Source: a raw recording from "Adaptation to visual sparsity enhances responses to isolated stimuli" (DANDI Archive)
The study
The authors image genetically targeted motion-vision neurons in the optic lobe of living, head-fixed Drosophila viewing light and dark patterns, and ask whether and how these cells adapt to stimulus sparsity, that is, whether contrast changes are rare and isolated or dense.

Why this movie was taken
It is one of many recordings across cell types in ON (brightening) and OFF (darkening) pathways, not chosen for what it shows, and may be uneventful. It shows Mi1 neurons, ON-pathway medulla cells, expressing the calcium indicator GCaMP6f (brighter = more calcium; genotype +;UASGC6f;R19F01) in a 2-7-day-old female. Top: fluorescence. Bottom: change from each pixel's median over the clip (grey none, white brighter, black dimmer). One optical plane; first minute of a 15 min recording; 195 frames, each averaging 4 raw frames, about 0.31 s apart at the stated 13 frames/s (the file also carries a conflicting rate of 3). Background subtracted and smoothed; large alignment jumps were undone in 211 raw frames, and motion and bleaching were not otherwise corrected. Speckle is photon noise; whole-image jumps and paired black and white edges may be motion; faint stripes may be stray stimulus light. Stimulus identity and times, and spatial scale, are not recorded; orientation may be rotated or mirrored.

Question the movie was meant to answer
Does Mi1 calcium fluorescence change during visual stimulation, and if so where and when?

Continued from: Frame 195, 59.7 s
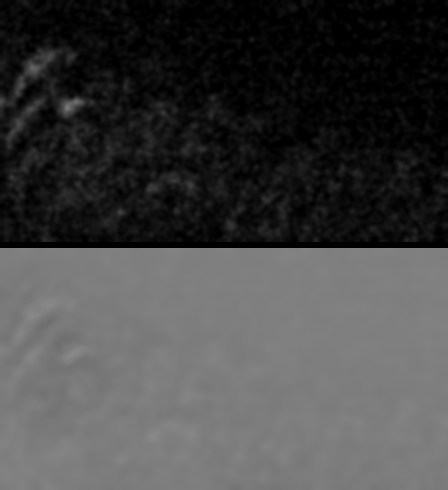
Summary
Mi1 neurons carry brightening signals from L1 to T4 in the fly's motion pathway. In other work, brightening hyperpolarises L1, which releases less inhibitory glutamate, so Mi1 depolarises and admits calcium; GABA receptors also contribute (PMC6845231). Here the Mi1 population rests at low fluorescence and repeatedly produces brief calcium rises. A small one at 0.6 s spares the far side. A strong one, from 3.7 s to a peak near 4.3 s, rises at the same time in all imaged columns.

Nine ordered sweeps follow, reaching the central columns near 6.9, 12.5, 19.2, 24.9, 31.2, 36.9, 43.6, 49.3 and 55.6 s, about every 6.1 s. They alternate strictly: near to far at 6.9, 19.2, 31.2, 43.6 and 55.6 s, far to near at the four times between. Each crosses the imaged columns in roughly 0.3 to 0.6 s and largely clears within about a second of its local peak. This is what a bright edge or bar moving to and fro across the visual map would produce. The central gains show no progressive weakening. By 59.7 s the population is at rest.

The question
The movie answers this largely, but not the stimulus part. Mi1 calcium fluorescence clearly changes: neurites and arbors across the imaged neuropil brighten while tissue-free areas stay almost dark, then fade in place. It changes everywhere at once near 4 s, and afterwards in an order that reverses with each repeat. The order survives alignment of the frames, and the synchronous rise near 4 s shows no such order, so tissue movement does not explain it. The clearest sequences are 12.3 to 12.9 s, 24.6 to 25.8 s, 43.7 to 44.6 s and 55.4 to 56.3 s.

Regular timing and alternating direction strongly suggest visual drive, but without stimulus times no rise can be tied to a known stimulus. Delays within a sweep are close to the 0.31 s frame interval, and the conflicting frame rate leaves absolute timing unsure. Adaptation to sparsity cannot be judged.

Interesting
1. Mi1 columns are recruited in opposite orders on successive repeats, nine times in a row. A feature sweeping to and fro is likeliest, since Mi1 maps visual space; finely timed patches could mimic it. Confidence in the alternation is high and in its cause moderate. Mapping receptive fields and then sweeping edges in known directions would test it.

2. Recovery follows the same order as recruitment. The parallel neurites outlast the other regions after far-to-near sweeps (25.8, 50.5 s), but the far side outlasts them after near-to-far ones (20.3, 44.6, 56.3 s). The lag is therefore mainly arrival time, not slower calcium clearance in one compartment. Confidence is high for the main pattern; full-field flashes would show any smaller remaining difference.

3. The response near 4.3 s is two to three times as large as the central sweep responses, is synchronous, and leaves a raised resting level, most in the parallel neurites, that declines over the minute. Another fly's Mi1 recording also has a small rise near 0.6 s and a large one near 4.5 s, so events tied to the start of the protocol, such as the display coming on, are likelier than spontaneous or behaviour-linked activity. The response is secure; its cause, and whether the raised level is calcium or focus, are not. Stimulus logs and a recording in darkness would decide.

